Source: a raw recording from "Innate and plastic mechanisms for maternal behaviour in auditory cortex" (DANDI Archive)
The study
Pups away from the nest emit ultrasonic distress calls, and virgin females can learn to retrieve them while co-housed with a mother and litter. The authors imaged calcium in excitatory or inhibitory auditory cortex neurons of female mice during tones, pup calls and calls morphed in tempo, to ask how much call sensitivity is innate and how experience shapes it.

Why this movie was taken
It is one of many recordings, made to compare responses before and after co-housing. Mouse NV25 (listed as C57BL/6) is a pup-naive virgin at baseline. Two-photon imaging in vivo shows inhibitory neurons carrying a calcium indicator (type not recorded); a cell brightens as calcium rises with firing. Morphed pup calls (changed interval between syllables) were played, but sound times are not stored. One grey panel, 232 frames, about 0.26 s apart, 0 to 59.14 s, an excerpt (raw frames 356-589 of 2020). Three-frame running mean (0.8 s) and slight smoothing blur fast changes; contrast is fixed. Motion and bleaching are not corrected, so shifts of the whole field may be movement. Scale not recorded; the picture may be rotated or mirrored. The clip was not chosen for its content and may be uneventful.

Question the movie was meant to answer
Does calcium in inhibitory neurons of a pup-naive female change while morphed calls are played, and if so in which cells, when, and how alike are the cells?

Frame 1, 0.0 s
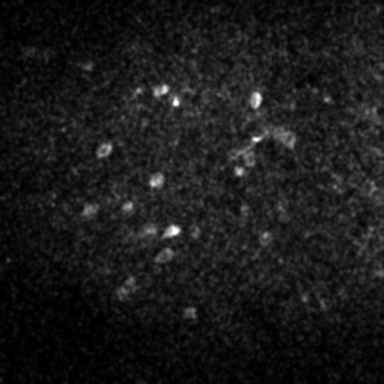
Inhibitory neurons of the auditory cortex are sitting at mixed resting brightness in an awake-or-anaesthetised state we are not told, in a female that has never cared for pups. About twenty labelled cell bodies lie scattered among unlabelled tissue, as expected for interneurons, which in mouse cortex are a minority among excitatory cells. Several somata are rings with dark centres, because the indicator fills the cytoplasm and is kept out of the nucleus; that suggests healthy cells. One cell tapers into a teardrop, probably where a dendrite leaves the soma, and a thin neurite with a bright swelling runs between dimmer somata.

In other work, sound reaches these cells through thalamic and local excitatory synapses; spikes open voltage-gated calcium channels, and the cells release GABA that limits and times their neighbours' firing. Calcium rises quickly and clears over hundreds of milliseconds or more, so the indicator reports bursts better than single spikes. Changing the interval between syllables tests whether this inhibition is tuned to call tempo before maternal experience.

A few cells are much brighter than the rest, but one frame cannot separate recent firing from indicator level or depth. Only changes within each cell will show activity, and without sound times they cannot be assigned to a call.

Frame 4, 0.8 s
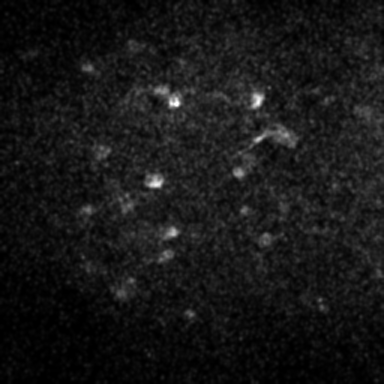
The brain has most likely moved a few micrometres in depth, so the plane now cuts the same interneurons at different levels; this is not convincing evidence of firing. The cells change outline along with brightness: the sharp ring-shaped soma fades to a blur, the small bright cell beside the upper pair widens into a ring around a dark nucleus, and the central soma broadens and brightens. Calcium entry would brighten a cell without redrawing its cross-section. The teardrop cell dims over the same interval, and opposite changes across the field also fit tissue displacement, though a calcium rise in the central cell cannot be excluded.

The changes build over about half a second and have not reversed, which suggests a posture change or slow tissue shift more than one heartbeat.

The new level also shows the neurite running continuously into the crescent-shaped soma, so it is probably that cell's own dendrite rather than a process passing between cells.

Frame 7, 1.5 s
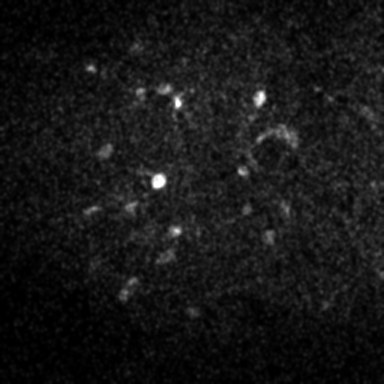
The tissue is still moving rather than clearly signalling: most somata slide together by a fraction of a cell diameter, and many are cut at a new level. The cell of the upper pair that showed a dark centre narrows and now shows short processes, a small soma appears beside the pair, and the ring-shaped soma near the lower dim cells loses its outline. Most of this happens between about 1.0 and 1.3 s and then holds, so the brain may be settling at a new depth.

The central soma brightens most, from a mottled profile to a compact, filled disc with a faint process. The plane may have reached cytoplasm above or below its nucleus, though a calcium rise could add to this; its decay at a stable depth would help decide.

The "crescent-shaped soma" now looks more like part of an arc around a dark space wider than any cell body, possibly a blood vessel, so calling it a soma with its own dendrite was too confident.

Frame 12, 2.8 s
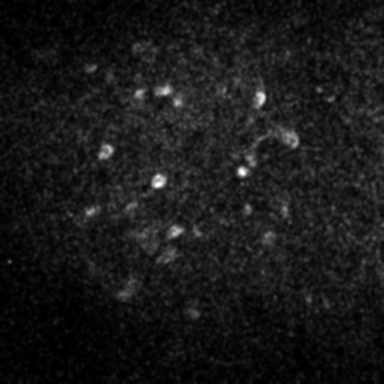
The brain is still drifting slowly in depth, so the plane moves through the interneurons with little sideways shift, and the earlier idea that it had settled was premature. From about 2.0 s, the cell to one side of the central soma sharpens from a dull patch into a ring around its nucleus, while the lower cell of the upper pair fades. Drift over about a second fits tissue relaxing after a movement better than pulsation.

The central soma dims as a dark nucleus appears within it, so its earlier peak probably owed much to its level of section. Calcium clearance could contribute, since a saturated display might have hidden the nucleus at the peak.

The small soma beside the arc brightens mostly after 2.0 s without forming a ring; firing is possible but unproven.

The end of the arc now resolves into a ring-shaped soma, so the original reading was at least partly right: a cell body with a probable process curving along the dark space.

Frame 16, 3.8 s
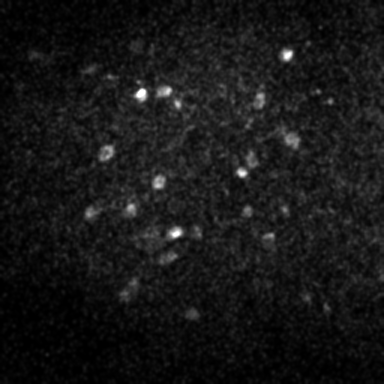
The brain keeps shifting, but two interneurons now brighten enough to be the best candidates so far for real calcium rises. A soma beyond the upper isolated soma, not visible at 2.8 s, appears faintly at 3.1 s, is among the brightest by 3.3 s and stays bright. The outer small cell beside the upper pair triples over the same second. Calcium entry during a burst could do this, since the onset is quick and the level then holds. Entry into the plane is the main alternative, because neither cell was clearly cut through its middle beforehand.

They may not be alone. The small round soma beside the dendrite and a small dim soma next to the bright lower cell both peak near 3.3 s, and the ringed soma is bright too, so several interneurons may share an input. The field slips back sideways just then, so movement may contribute, or arousal may move the brain and excite the cells together.

Depth is clearly still changing. The arc's thin process fades by 3.6 s while the soma at its end remains, and the upper isolated and central somata dim as their nuclei show more clearly. A decay while neighbours hold their outlines would favour firing.

The arc's other end now resolves into a dim oval soma, so the "swelling" there was probably a second cell.

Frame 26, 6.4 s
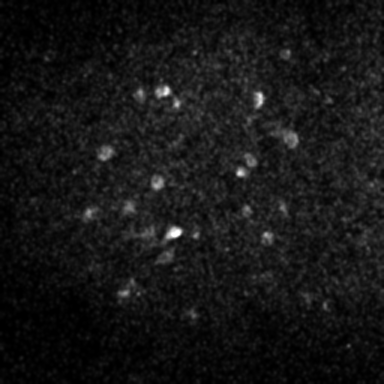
Two interneurons are most likely clearing calcium after a burst, which strengthens the firing reading of the last note. The soma beyond the upper isolated soma fades from 3.8 s, mostly within the first second, and ends as a faint small ring in the same place, as expected if the cell is still in the plane with less calcium around its nucleus. The outer cell beside the upper pair stays bright until about 4.6 s, then dims to under a third of its peak by 6.4 s, while its two neighbours largely hold. Both rose together, so they may share an input, but the later decay could mean longer firing, slower clearance or a saturated display hiding the early fall.

Slow drift in depth continues and could still contribute: the dim companion of a bright small soma sharpens into a ring, while a ringed cell farther away fills in. The upper isolated soma brightens gradually, mainly along one edge, so a new cut is at least as likely as firing. Most other cells change little, so the decay is confined to few cells.

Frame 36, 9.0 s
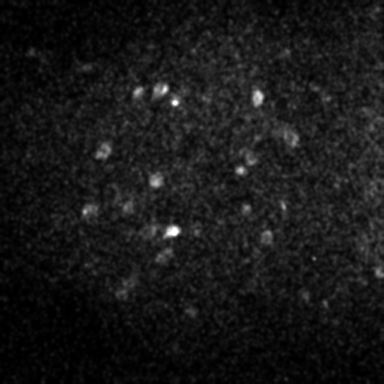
The tissue is still moving through the focal plane, and this accounts for most of the change better than a shared burst of inhibitory firing. Between about 6.9 and 8.4 s the isolated crescent-shaped soma opens into an oval with a dim centre, then looks filled by 9.0 s. The ringed companion of the small bright soma smears at 7.7 to 8.2 s and only partly regains its outline, while the ringed cell below the upper trio shows a clearer dark nucleus. These changes in cross-section, with a slight common sideways shift, point to displacement.

In the upper trio, the outer cell recovers only a little by about 8.2 s, to well under half of its 3.8 s peak, although the surrounding cells then look much as they did around 4 to 5 s. The soma beyond the upper isolated cell stays faint at that level too. Both facts favour calcium clearance for their earlier dimming over loss from the plane, though the match is imperfect. The smallest trio cell becomes a compact bright spot mostly after 8.4 s; firing is possible, but a new cut through its cytoplasm fits too. The brightest soma stays near display saturation, so changes in its calcium could be hidden.

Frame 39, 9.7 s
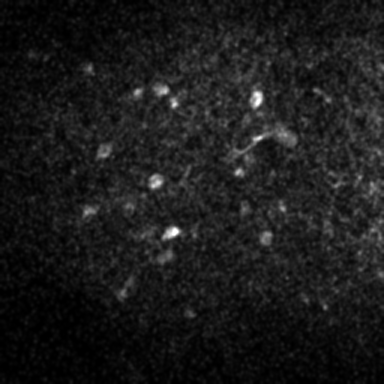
The brain has shifted in depth again, and the plane now cuts through dendrites as well as cell bodies. From 9.2 s the ringed soma beside the dark space loses its nuclear outline and becomes a hazy disc, while its curving process strengthens to 9.7 s. Finer processes appear across the neuropil on that side, and the upper isolated soma and the central soma both show darker nuclei. A dendritic calcium rise could add to the process's brightness, but its soma does not brighten with it. The averaging would spread a sudden jump over about three frames, so this may have been one quick movement.

In the upper trio, the compact spot dims and elongates by 9.7 s during the shift, which weakens its case as a firing cell.

The bright swelling now sits along the process, clear of the ringed cell below it, so it is probably a thickened stretch of dendrite rather than the second cell proposed earlier. The process resembles the one at 0 s, suggesting that the tissue has returned near its starting depth.

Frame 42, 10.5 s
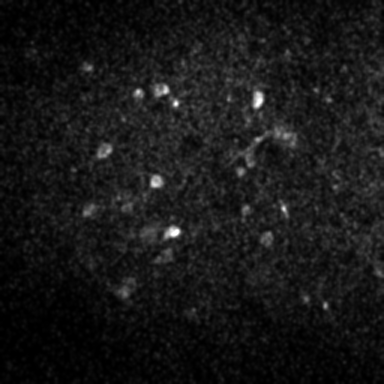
The brain is still sliding through the focal plane, so the dendrite-rich level of the last note was brief. The curving process and its swelling dim steadily from 10.0 s, while an elongated body comes into view just beneath, against the edge of the dark space. The soma at the process's end turns from hazy to patchy over the same half second. Fine processes in the neighbouring neuropil also fade. Falling dendritic calcium could contribute, but it would not by itself bring new outlines into view.

The elongated body is probably the dim oval soma seen at 3.8 s, or a branch of the process; so a second structure does lie there, separate from the swelling.

Farther below, a bright spot strengthens by 10.0 s and then gains thin tails. It looks more like an obliquely cut neurite than a firing soma, although local calcium cannot be excluded. The smallest cell of the upper trio becomes compact again but does not regain its 9.0 s brightness. Its outline therefore follows depth, while its steady fading could also be calcium clearing after a small burst.

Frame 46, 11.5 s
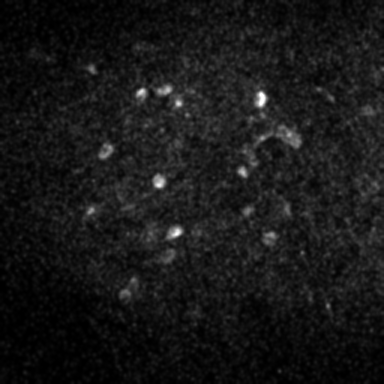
The brain continues to slide slowly in depth with a small common sideways shift, and this explains most changes without a shared burst of inhibitory firing. The lower hazy patch resolves by 11.5 s into a small ringed soma with a second profile beside it, while the central soma fills in and the isolated ringed soma sharpens. The spot with thin tails fades into a broad smear by 11.3 s, which supports an obliquely cut neurite leaving the plane.

The small round soma beside the curving process brightens steadily and stays compact, so it is the best firing candidate here. A cut through more of its cytoplasm fits equally well, because the elongated body next to it breaks into faint patches over the same second.

The process's straight extension fades first, by about 11.0 s, while the arc persists, so the dendrite probably forks and its branches lie at different depths. The soma at its end lengthens along the dark space, consistent with a cell lying against a vessel.

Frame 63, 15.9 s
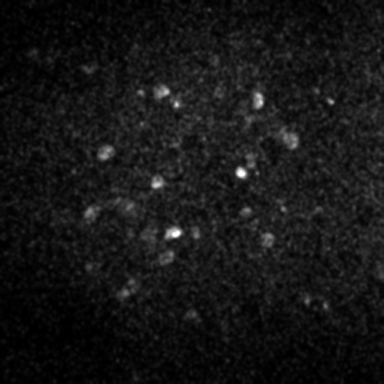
The small round soma beside the curving process is now the strongest candidate for a real calcium rise in this clip. It doubles by 12.3 to 12.8 s and stays bright to 15.9 s, while the process and the elongated body next to it fade and return as the brain moves in depth. At 15.1 s those neighbours look much as they did at 11.5 s, yet the soma is clearly brighter. Sustained or repeated firing could hold calcium up this long, and near-saturation could hide separate bursts. The depth match is imperfect, because the central soma was filled at 11.5 s but ringed at 15.1 s, so a cut through more cytoplasm remains possible.

One other cell follows in part: the small dim soma beside the bright lower cell, on the side facing the small round soma, gains about half from 12.5 s and roughly doubles by 15.5 s. The two may share an excitatory input. Most other cells do not join them, so this is not a field-wide response. The outer cell of the upper trio shrinks to a small spot by 15.9 s, probably leaving the plane.

The soma at the process's end is a rounded ring from 13.1 s, so its earlier lengthening probably included the base of its dendrite.

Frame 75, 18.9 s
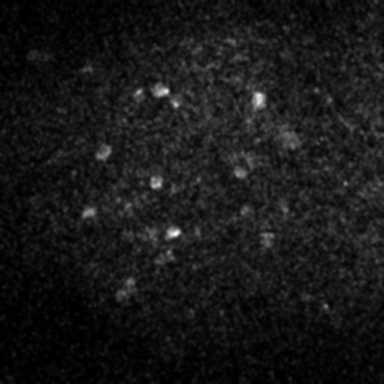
The small round soma beside the curving process is probably clearing calcium after its long bright period, as pumps remove calcium once firing slows. It loses about 40% of its brightness between 16.6 and 17.4 s while staying compact and in place, then fades further from about 18.2 s. The small dim soma beside the bright lower cell nearly halves between 16.9 and 17.7 s, having also risen with it. The central soma and the bright lower soma show no matching fall, which supports a response shared by these two small cells rather than by the whole field. Depth still matters: over the same second its neighbour, the elongated body, rounds into a dim ring, so it is probably a small soma rather than a branch of the process.

The further dimming to 18.9 s is weaker evidence, because the brain moves again. The soma at the process's end blurs, the lower ringed soma is broken by horizontal streaks, and fine neurites appear in the outer neuropil. The outer cell of the upper trio regains a larger profile, consistent with its having only left the plane. Without sound times, the decay cannot be tied to a call.

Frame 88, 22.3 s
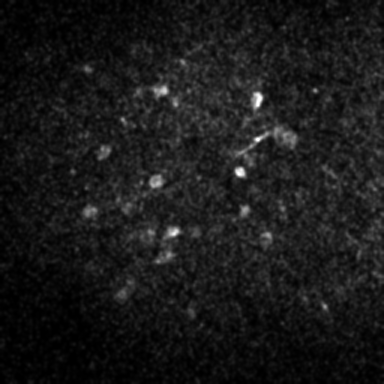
The small round soma beside the curving process probably enters a second calcium rise while the brain drifts back to a dendrite-rich level. It jumps up between 19.5 and 20.0 s, keeps rising to about 21 s and stays bright to 22.3 s. A dim soma just beyond it, away from the dendrite, roughly triples by 20.7 s and remains raised, and the small dim cell beside the bright lower soma doubles briefly near 21 s. Three separate small cells brightening within a second or so favours shared excitation over a new cut through one of them.

Depth changes too, so the reading is not certain: as the first cell jumps, the upper isolated soma brightens and narrows, the process reappears and the neighbouring dim ring breaks up. Yet the small round soma was no brighter when the dendrite was sharp at 0 and 9.7 s, so that level does not by itself account for the rise.

The dendrite sharpens gradually, ending as a straight, beaded process, while its soma shows a clearer nucleus. Fine neurites also appear near the upper trio and, by 21.8 s, below the central soma, so displacement is likelier than calcium in one dendrite. The streaked lower soma is whole by 19.5 s, consistent with a brief movement.

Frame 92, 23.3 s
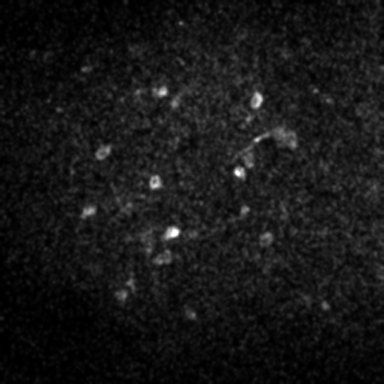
The brain is drifting away from the dendrite-rich level again, gradually over the second rather than in one jump. The far, beaded stretch of the curving dendrite fades steadily while the part nearest its soma persists, so this dendrite probably slopes through the plane, and lost calcium need not be invoked. Over the same interval the elongated body beneath it sharpens, the upper isolated soma opens into a ring around its nucleus, and the central soma shrinks to a small ring with a darker nucleus.

The bright lower soma brightens and fills out, mostly by 22.8 s, then holds. Firing is possible, but it changes in step with the shifting outlines around it, so a fuller cut through its cytoplasm is at least as likely.

The small round soma stays bright until 23.0 s and dims only slightly by 23.3 s, even as its neighbour comes back into view. That modestly favours raised calcium over depth alone, though near-saturation limits the comparison.

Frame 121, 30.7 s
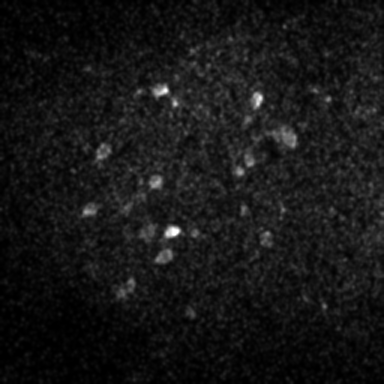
The small round soma beside the curving dendrite has probably cleared some calcium after its second long bright period, although the brain also drifts. It loses about a fifth of its brightness by 23.6 s, holds to 24.6 s, then falls unevenly to about half by 26.6 s and stays low without leaving its place. At 28.2 s the dendrite's straight stretch briefly returns beside it, but the soma does not recover. This favours slowed firing, with pumps removing calcium, over simple loss from the plane. The depth match is imperfect: the dendrite's bright swelling stays weak and the central soma's nucleus is less distinct than at 23.3 s.

Movement explains most other changes. Many outlines soften together at 27.1 s, then by 30.7 s the dendrite has largely gone while the elongated body becomes a compact oval, supporting its identity as a separate soma. The largest cell of the upper trio brightens and broadens, mainly by 27.1 s, so a fuller cut is as likely as firing. The bright lower soma gains slightly and stays near saturation for the whole interval while the small round soma falls, so these two cells do not follow one shared signal.

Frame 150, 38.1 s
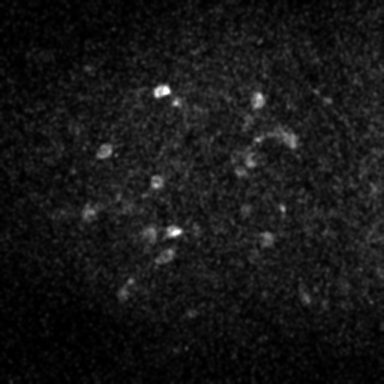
The small round soma beside the curving dendrite probably fires another burst, shorter than its earlier bright periods. It triples between 31.0 and 32.0 s, loses most of the gain by 33.0 s and then fades slowly to 38.1 s, as expected when calcium enters and is then pumped out. Its oval neighbour stays in view and barely brightens. When the dendrite and its swelling return at 38.1 s the soma stays dim, so the dendrite-rich level does not by itself brighten this cell.

The small dim soma beside the bright lower cell doubles and returns over the same two seconds, and the dim soma beyond the small round one rises more weakly. The largest upper-trio cell, the oval and the dendrite's parent soma do not rise with them, so shared firing in a small group is now likelier than a common shift. The bright lower soma sits near saturation from 31.0 to 32.8 s, so whether it joins is hidden; it then declines.

Depth still contributes: at 32.0 s the dendrite's arc reappears faintly, and by 38.1 s the small round soma is a broad, faint profile, perhaps cut nearer its edge. The largest trio cell brightens by about half over the interval and the oval changes little, which drift could explain; the central soma shows a clearer nucleus at 38.1 s.

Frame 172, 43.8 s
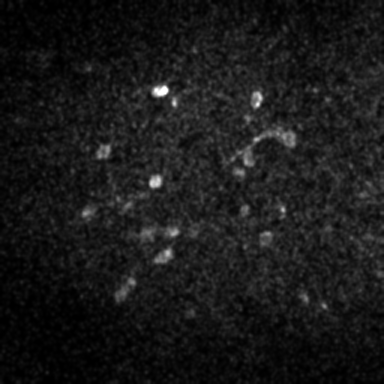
The central soma probably fires a brief burst just as the bright lower soma clears calcium, so these two interneurons diverge rather than respond together. The central soma doubles between 39.9 and 40.7 s, keeping its ring outline while its rim brightens, and loses most of the gain by 41.5 s. Smaller brightenings follow near 42.2 and 43.8 s. Brightening without a redrawn outline, and decay within a second, fit calcium entry and removal. The dendrite's parent soma brightens modestly at 40.4 to 41.0 s, so a depth step may add to the change.

The lower soma flickers up at 39.4 s, loses about 40% by 40.2 s and is down to roughly 40% by 43.5 s, patchy but in place, as expected if firing slows and pumps remove calcium after a long active period. Its dim neighbours change little, and the ringed cell just below it brightens.

Drift remains a rival explanation: the curving dendrite's straight stretch appears faintly at 39.9 s, is lost and returns sharply at 43.8 s. Yet the lower soma was clearly brighter at 39.9 s, on a roughly similar level, which modestly favours calcium loss.

The small round soma beside the dendrite stays dim through both returns, further evidence that this level alone does not brighten it.

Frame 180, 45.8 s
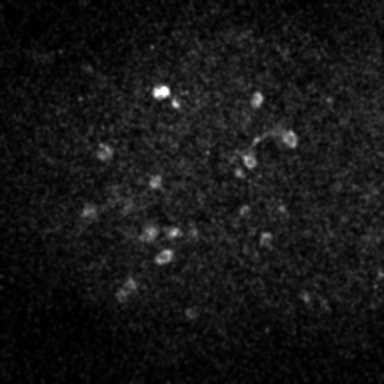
The central soma's possible calcium rise has ended, so it was brief at most rather than the start of a sustained response. It is still bright at 44.0 s, loses much of that by 44.5 s and is a dim, mottled profile by 45.8 s. Calcium clearance could do this, but the brain shifts in depth at the same time, and this explains most of the scene.

Over the same step, the straight far stretch of the curving dendrite fades while its arc persists. The oval soma beneath it and the soma at its end then open into clear rings, and the ringed cell below the lower soma regains its dark nucleus. The dendrite's base swells beside its soma at 44.8 to 45.1 s and thins again, more likely a changing cut than local calcium.

The small round soma becomes compact and slightly brighter around 44.8 s, then eases back; this is too small, and too closely timed with the shift, to call a burst. No shared inhibitory response appears.

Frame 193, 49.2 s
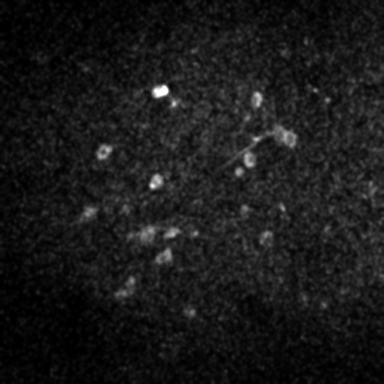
The brain is drifting back to its dendrite-rich level, and this explains most of the change better than a shared inhibitory response. From about 47.6 s the straight far stretch of the curving dendrite re-emerges. It weakens at 48.6 s, when several lower cells smear sideways in a probable brief movement, then is sharp at 49.2 s. The isolated ringed soma regains a clear nucleus, while the ringed cell below the lower soma fades to an irregular profile.

The central soma is the likely exception. It is a compact ring at 47.6 s, dims during the smear, then nearly doubles between 48.6 and 49.2 s. The dendrite's swelling brightens only slightly over that half second, and the soma was dim at 48.1 s with the dendrite already visible. The start of a calcium rise is therefore likelier than depth alone, although recovery from the movement must account for part of it.

The dendrite's base swells beside its soma again and persists, so it may be a thick branch point or a second, closely apposed cell. The small round soma shows no burst.

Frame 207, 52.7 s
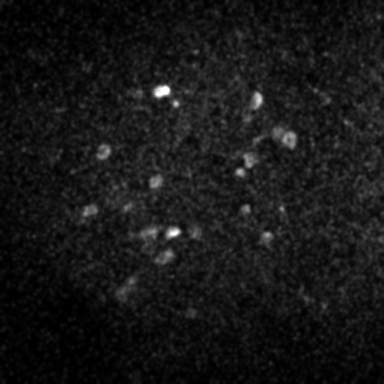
The central soma probably fires a brief burst and then clears calcium, while the lower soma brightens later, so these two interneurons again follow separate time courses. The central soma climbs to about three times its 48.6 s level by 49.7 s, loses over a third of that by 50.4 s and is a dim profile by 52.2 s. Its outline hardly changes and a dim nucleus can still be made out at the peak, although partial saturation softens it, and the far dendrite stretch has already weakened. The cells at the dendrite's base also peak near 50 s, so a depth step may contribute.

The lower soma brightens modestly from about 50.4 s and is compact at 52.7 s. This could be renewed firing, but the dendrite fades back over the same seconds and the ringed cell below fills in, so a fuller cut is also plausible.

By 52.7 s the swelling beside the dendrite's parent soma separates into its own rounded profile, which favours a second, closely apposed cell. The small round soma brightens only modestly.

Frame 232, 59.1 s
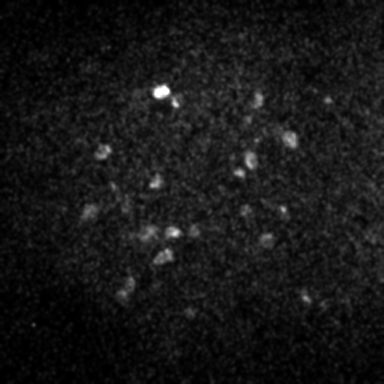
The bright lower soma probably fires one clear burst and then clears its calcium. It doubles between 53.2 and 54.8 s, grows fuller, then declines stepwise and is a dim, patchy profile by 59.1 s. At 53.8 and 58.1 s, the curving dendrite, its oval neighbour and the ringed parent soma lie at roughly similar levels, yet the lower soma is clearly dimmer at the later time. That favours calcium loss, though the match is imperfect because the dendrite is fainter.

The small round soma almost doubles between 52.7 and 53.5 s, and the small dim soma beside the lower cell peaks in the same half second. The dendrite gains little then, and the small round soma stays fairly bright from 55.5 to 57.1 s, when the dendrite is weakest, so shared firing explains these changes better than depth. The lower soma peaks about a second later, so it may be recruited by the same input but is not locked to the pair.

The brain still drifts: the dendrite comes and goes, the oval soma sharpens into a ring, and the second cell beside the dendrite's parent soma leaves the plane. The largest upper-trio cell reaches its brightest at the end and saturates, from calcium or a fuller cut. Candidate responses remain few and unassignable to calls; the best shared response is limited to small cells rather than spread across the field.

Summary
In other work, auditory cortex interneurons receive thalamic and local excitatory input. Firing admits calcium, pumps remove it, and released GABA limits and times neighbouring activity. Here about twenty labelled cells are visible while the brain moves in depth, so rings, filled discs and dendrites come and go.

A few cells probably also fire. A soma beyond the upper isolated cell and the outer upper-trio cell flare together at 3.1 to 3.8 s and decay over about three seconds; the first never returns to that brightness. The small round soma beside the curving dendrite is bright from about 12 to 16.6 s and from 20 to 23 s, then briefly near 32 and 53.5 s. The small dim soma beside the bright lower cell rises with it. The central soma doubles or triples briefly at 40.7 and 49.7 s; its larger 1.5 s peak is confounded by movement. The bright lower soma is high from about 23 to 39.4 s, then falls, and bursts again from 53.2 s, peaking near 54.8 s. The largest upper-trio cell slowly more than doubles and saturates.

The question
Partly. Calcium probably changes in several inhibitory neurons of this pup-naive female, but the movie cannot show that morphed calls caused it. Most candidates keep separate time courses: the central and lower somata even move in opposite directions near 40 s. The exception is the small round soma and its dim partner, which rise together near 3.3, 12.5, 21, 32 and 53.5 s. Their faster changes correlate (r = 0.6), more than at any time offset tried, and this survives removing changes shared with other cells. In another baseline recording of the same field in this mouse, the pair again rises together (r = 0.8) along with a third dim soma that joins here near 21 s, while surrounding outlines largely hold. No response spreads across the whole field, except possibly at 3 to 4 s, when the tissue also moves. Uncorrected depth motion and near-saturation could still hide or mimic responses, and without sound times call or tempo tuning cannot be judged.

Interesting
1. The small round soma and its partner may belong to a co-active subgroup, driven by common input, arousal or electrical coupling, which can synchronise firing of cortical interneurons (PMC5511827). In auditory cortex, individual interneurons change in either direction with arousal (PMC10216262). Confidence in the pairing is moderate; the mechanism is a guess. Sound, pupil and running records plus subtype labelling would test it.

2. The largest trio cell, the oval soma by the dendrite and the dim neighbour on the lower soma's far side brighten together over the last half minute, as the outer trio cell stays nearly lost. In the other recording the same three dip together when the dendrite's swelling returns, so slow drift is the likelier cause; a slow rise in activity is not excluded. Uniform bleaching cannot explain it. Registration to a depth stack with a calcium-insensitive second fluorophore would separate these.

3. A soma at the edge of a dark space sends a dendrite curving along it (0 and 38.1 s). The space may be a vessel, making this a perivascular interneuron. In other mouse cortex, activating somatostatin or nitric oxide synthase interneurons was enough to change blood flow (PMC7174996). The dendritic link is fairly secure, the vessel uncertain and the function a guess. Intravascular dye, subtype labelling and single-cell stimulation while measuring vessel diameter would test it.

